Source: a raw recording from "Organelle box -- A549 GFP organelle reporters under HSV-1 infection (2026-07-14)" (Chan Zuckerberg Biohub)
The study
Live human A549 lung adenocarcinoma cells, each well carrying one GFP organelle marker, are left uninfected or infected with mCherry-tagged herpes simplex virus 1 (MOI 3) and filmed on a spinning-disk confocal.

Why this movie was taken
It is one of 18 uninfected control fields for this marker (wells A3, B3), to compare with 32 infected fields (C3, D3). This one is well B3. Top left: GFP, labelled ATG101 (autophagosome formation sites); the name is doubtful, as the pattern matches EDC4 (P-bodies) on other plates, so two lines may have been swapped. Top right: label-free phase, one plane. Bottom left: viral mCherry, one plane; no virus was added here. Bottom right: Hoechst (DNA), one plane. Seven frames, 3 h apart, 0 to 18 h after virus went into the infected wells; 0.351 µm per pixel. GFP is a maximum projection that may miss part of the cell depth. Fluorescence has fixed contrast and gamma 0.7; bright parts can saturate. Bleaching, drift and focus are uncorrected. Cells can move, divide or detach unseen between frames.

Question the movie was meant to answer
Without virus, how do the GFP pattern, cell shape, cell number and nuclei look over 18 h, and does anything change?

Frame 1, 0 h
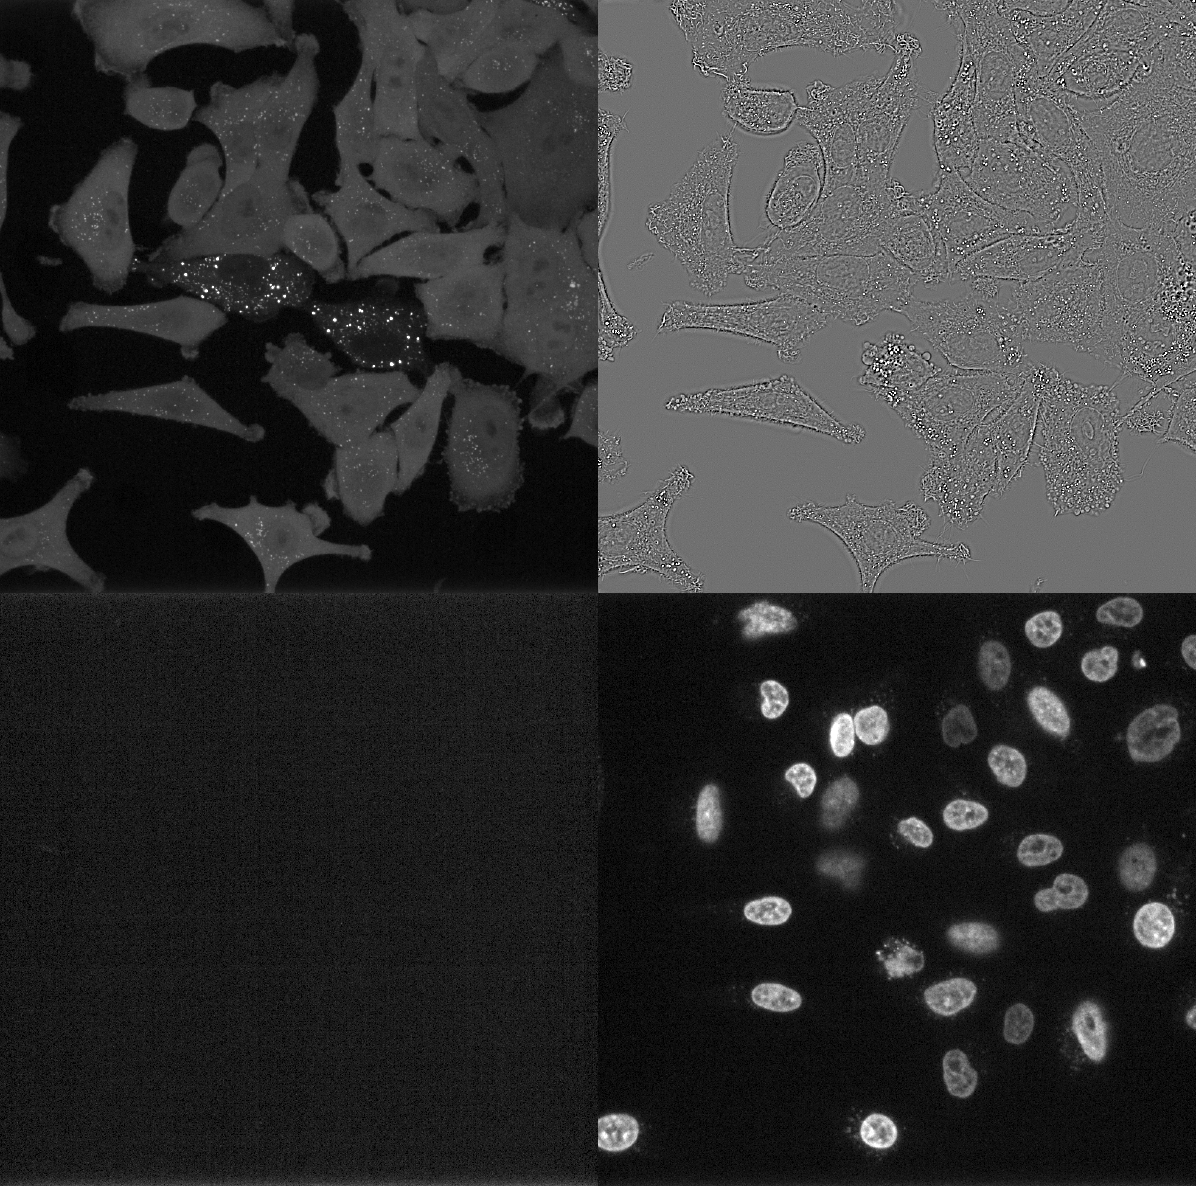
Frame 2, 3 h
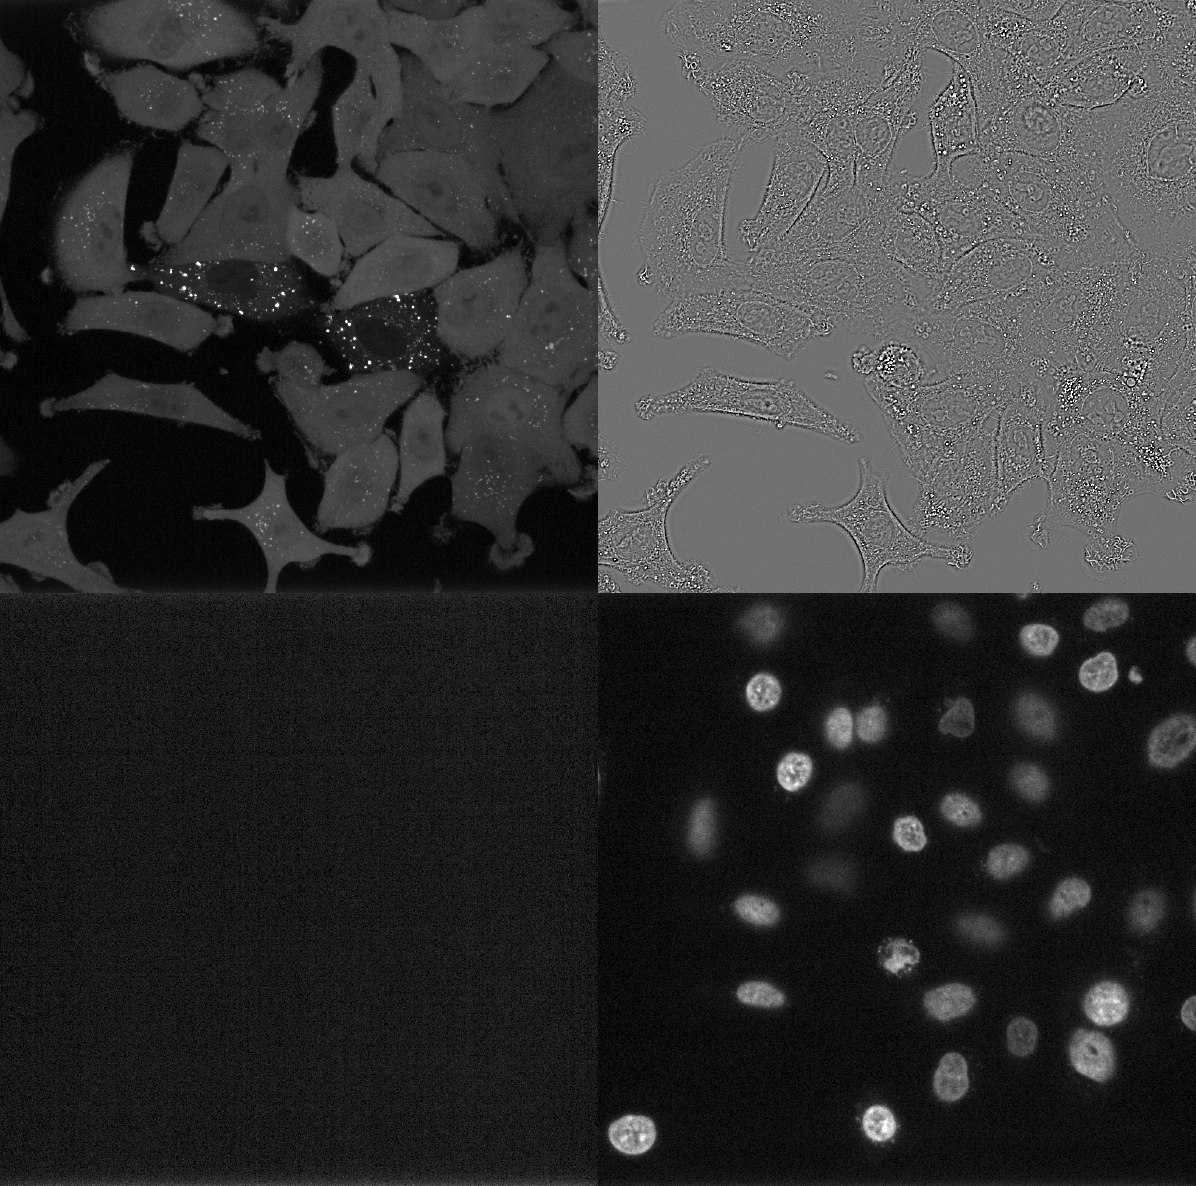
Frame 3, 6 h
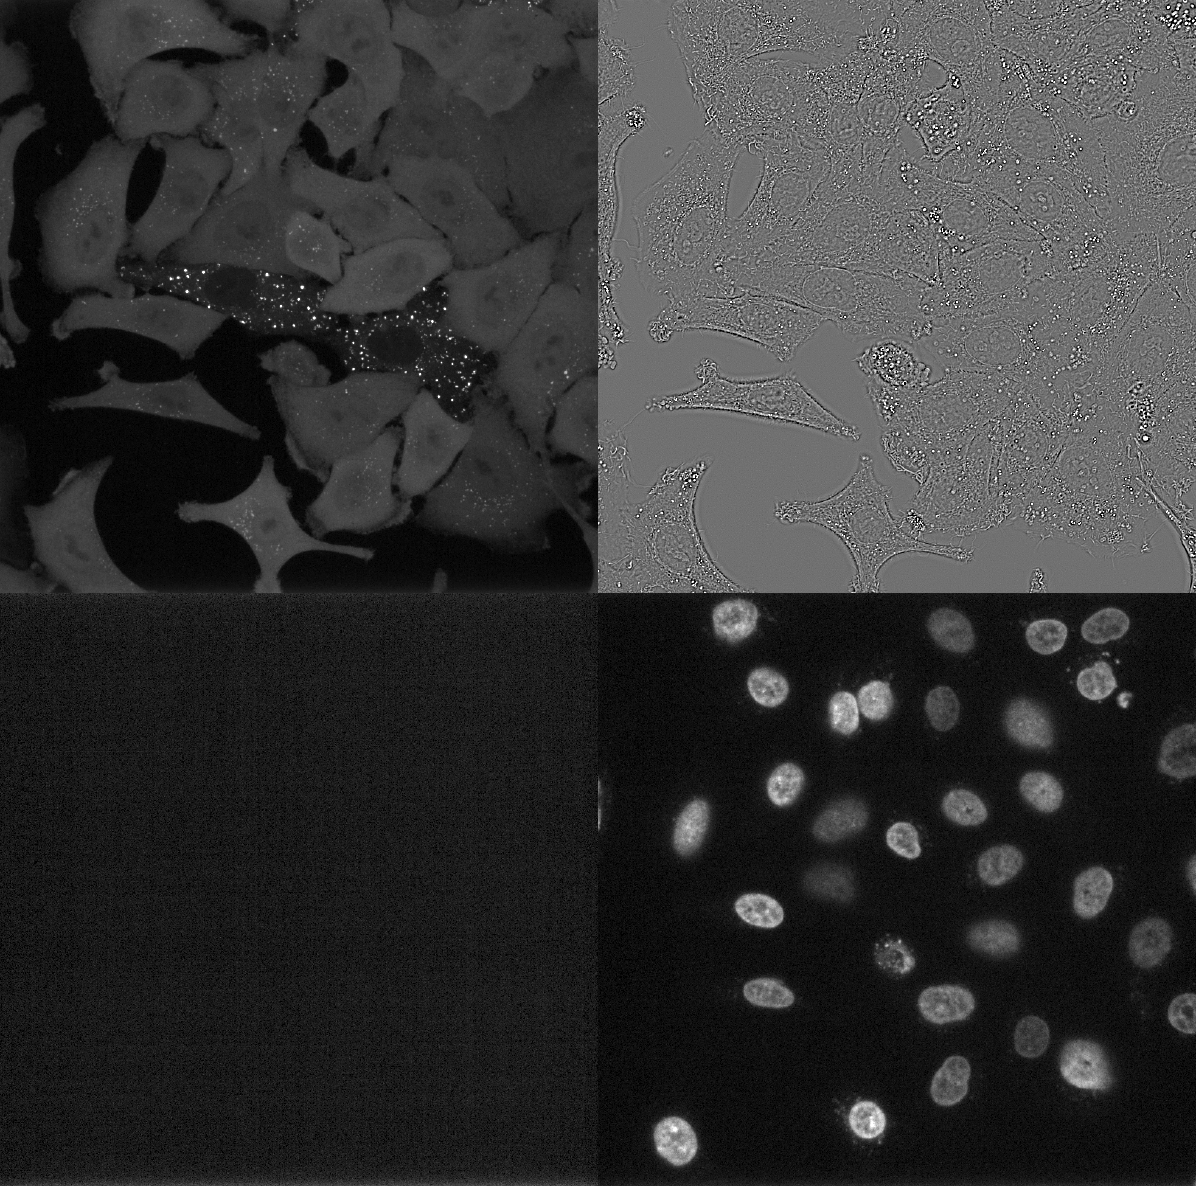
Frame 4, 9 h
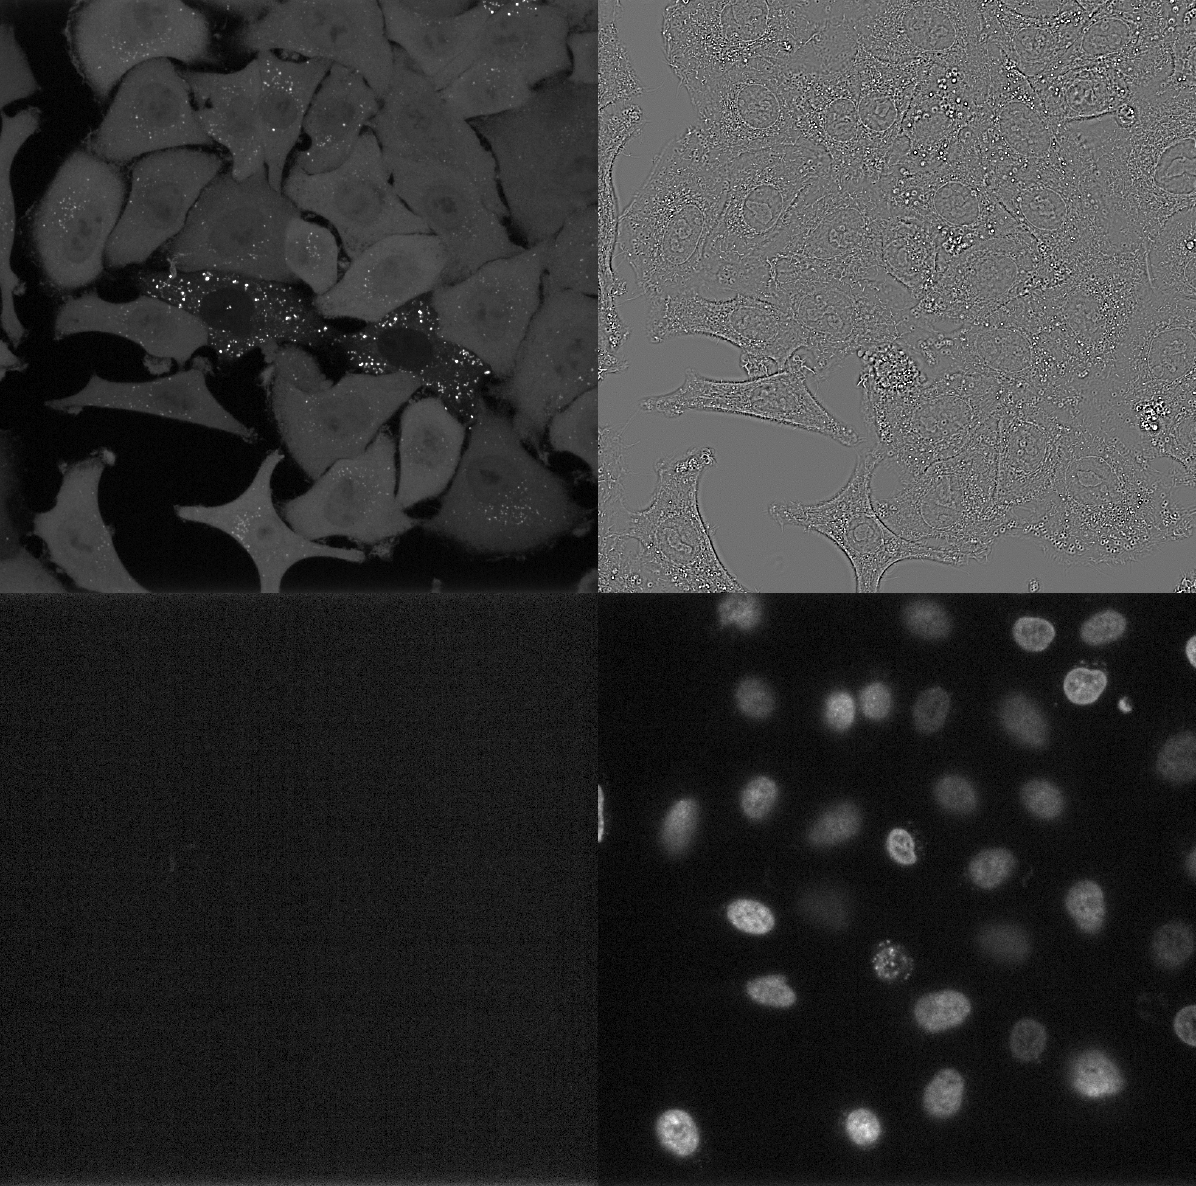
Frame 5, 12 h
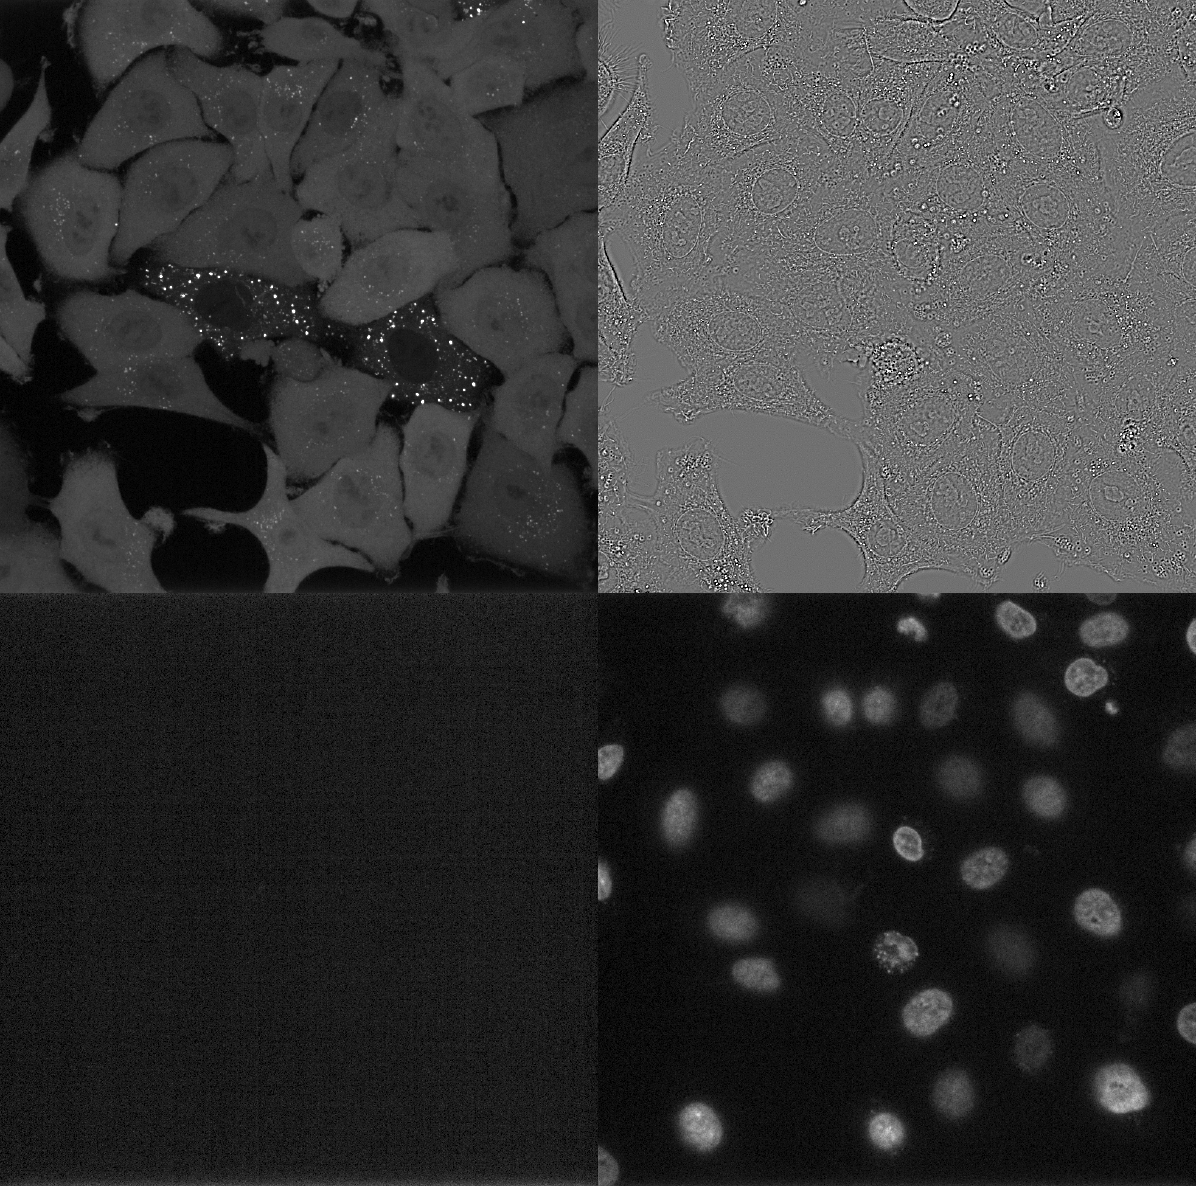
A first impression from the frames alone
Two marker patterns in one well could be two tagged lines mixed, not one protein in two states. Seen: punctate and ordinary cells differ in two ways at once, dots and nuclear signal. Ordinary cells have nuclei about as bright as the cytoplasm with few dots, while punctate cells have dark nuclei and a dim cytoplasm. No intermediate cell is obvious. Known: EDC4 is a P-body scaffold, whereas ATG101 is mostly diffuse until autophagy is induced. Inference: the doubtful label might reflect partial cross-contamination, with the minority carrying an EDC4-like tag and the majority ATG101 or a free or cleaved GFP. A single line with variable condensation remains possible. This matters because any infected versus uninfected puncta count would depend on the mix.

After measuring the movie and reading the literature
Well labelled one marker probably holds two lines
In three of four uninfected fields of human lung cells meant to carry one glowing protein, a few cells (about 1 in 20) show a different pattern of large bright dots, dim cytoplasm and dark nucleus that lasts through the 18 hours and seems to pass to daughters, which suggests, without proving, a second kind of tagged cell.

The deciding tests, genotyping and staining for EDC4 and ATG101, cannot be run on these movies. What follows shows two kinds of cell, not their cause.

Each control well should hold one A549 line with one GFP-tagged protein. Most cells have an even cytoplasm, a nearly as bright nucleus and small faint dots. A few have large bright dots, a dim cytoplasm and a dark nucleus. They occur in 3 of 4 control fields, covering both wells, and at 0 h in neither infected field (0 of 64 cells, about 3 expected). They are 5 of 110 nuclei at 0 h and come from only about 6-7 founders.

Measured over 840 cell-frames, dot contrast leaves a gap: ordinary cells end at 5.9 and true punctate cells begin at 8.7. The nuclear ratio differs, 0.67 against 0.90, but overlaps: 5 of 36 punctate cell-frames exceed 0.8 and 7 of 804 ordinary ones fall below 0.75. Some dim ordinary cells have partly dark nuclei. So "no intermediate" holds for dots, and less strictly for nuclei.

Maximum projection could blur dots into the cytoplasm and exaggerate the dark nucleus, and saturation clips the dots. The contrast survived lower-quartile sampling, background subtraction and comparison with dim ordinary cells. Neighbours in the same exposure differ, so projection is unlikely to create the classes.

In the main movie two punctate cells persist to 15 h and four are present at 18 h; in A3_5 one becomes two. The three divisions are inferred from 3 h snapshots; all six apparent daughters are punctate.

The altered nuclear ratio suggests different tagged molecules, since simple condensation should not change it. This is inference. A P-body scaffold such as EDC4 fits the large cytoplasmic dots, while ATG101, LC3B or free GFP might give the majority (background knowledge). One piece of evidence I first favoured failed: within each field, dots of both classes fall or rise together, so their timing does not indicate different proteins.

A mixed second line is my leading reading (50%). One edited pool with different integrations (30%) would look the same; the nearest paper opened, PMC10226222, documents such pools by sequencing. One protein in two inherited states remains possible (10-15%). The record mentions no mixture. The value is quality control: puncta counts should be made per class, because a few cells carry much of the dot signal.

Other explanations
1. One edited pool with different integrations (on-target, partial or off-target), about 30%. For: discrete and apparently heritable; knock-in pools contain several mis-integration types (PMC10226222) and clones differ in genotype (PMC11037917). Against: the minority pattern looks like an organelle rather than diffuse tag. Images cannot separate it from mixing.
2. One tag, two stable cell states, about 15%. For: same cell type, siblings share states, dot totals of both classes drift together within a field, some dim ordinary cells have partly dark nuclei. Against: altered nuclear ratio, gap in dot contrast, no switch in the few cells followed.
3. Imaging artefact producing the whole difference, about 2%. Adjacent cells share exposure and focus; the contrast survives linearisation, background and haze tests. Projection may exaggerate the ratio.
4. Dying or infected cells, about 1%. They persist and appear to divide; mCherry is at background; nuclear area is ordinary.
5. Labels reversed or the majority being another marker. Affects names, not the two classes; untested.

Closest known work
Nearest opened: PMC10226222 (passages). Same: fluorescence-sorted knock-in pools contain mixed precise and imprecise integrations. Differs: other genes and cells, found by sequencing, and mNG-positive cells showed the expected localisation. Left as new: only this dataset's own two-class observation.
PMC11037917 (opened, passages): clones of one split-mNeonGreen edit differ in genotype. Differs: iPS cells, no two-pattern mixture in the passages read.
PMC9987799 (opened, passages): GFP-EDC4 in cytoplasmic dots, spread through cytoplasm when LSm14a is depleted, so one EDC4 protein can change dot state. Differs: HEp-2 transfection; no nuclear ratio in the passages read.
PMC12187132 and PMC8143212, opened, passages: ULK complex and ATG13 puncta; no ATG101 nuclear ratio found.
PMC12346671 (not opened; abstract): knock-in pools and random integration.

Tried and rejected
- Different dot time courses as evidence for different proteins: withdrawn. Pooled medians suggested it, but within fields both classes fall (main) or rise (A3_8) together.
- Dot total alone: overlaps with dot-rich ordinary cells.
- Nuclear ratio alone: overlaps and is disturbed by crowding and failed segmentation (values to 2.9).
- Dot-contrast cut of 5: two false punctate calls, raised to 7.5; one false call remains.
- Gaussian mixtures: three components beat two, so they do not prove exactly two groups; cell-frames are not independent.
- GFP conservation as a condensation test: prevented by projection and saturation.
- Dot behaviour in mitosis: no punctate mitosis caught.
- A check opened an irrelevant paper; a check refused, search limit reached.

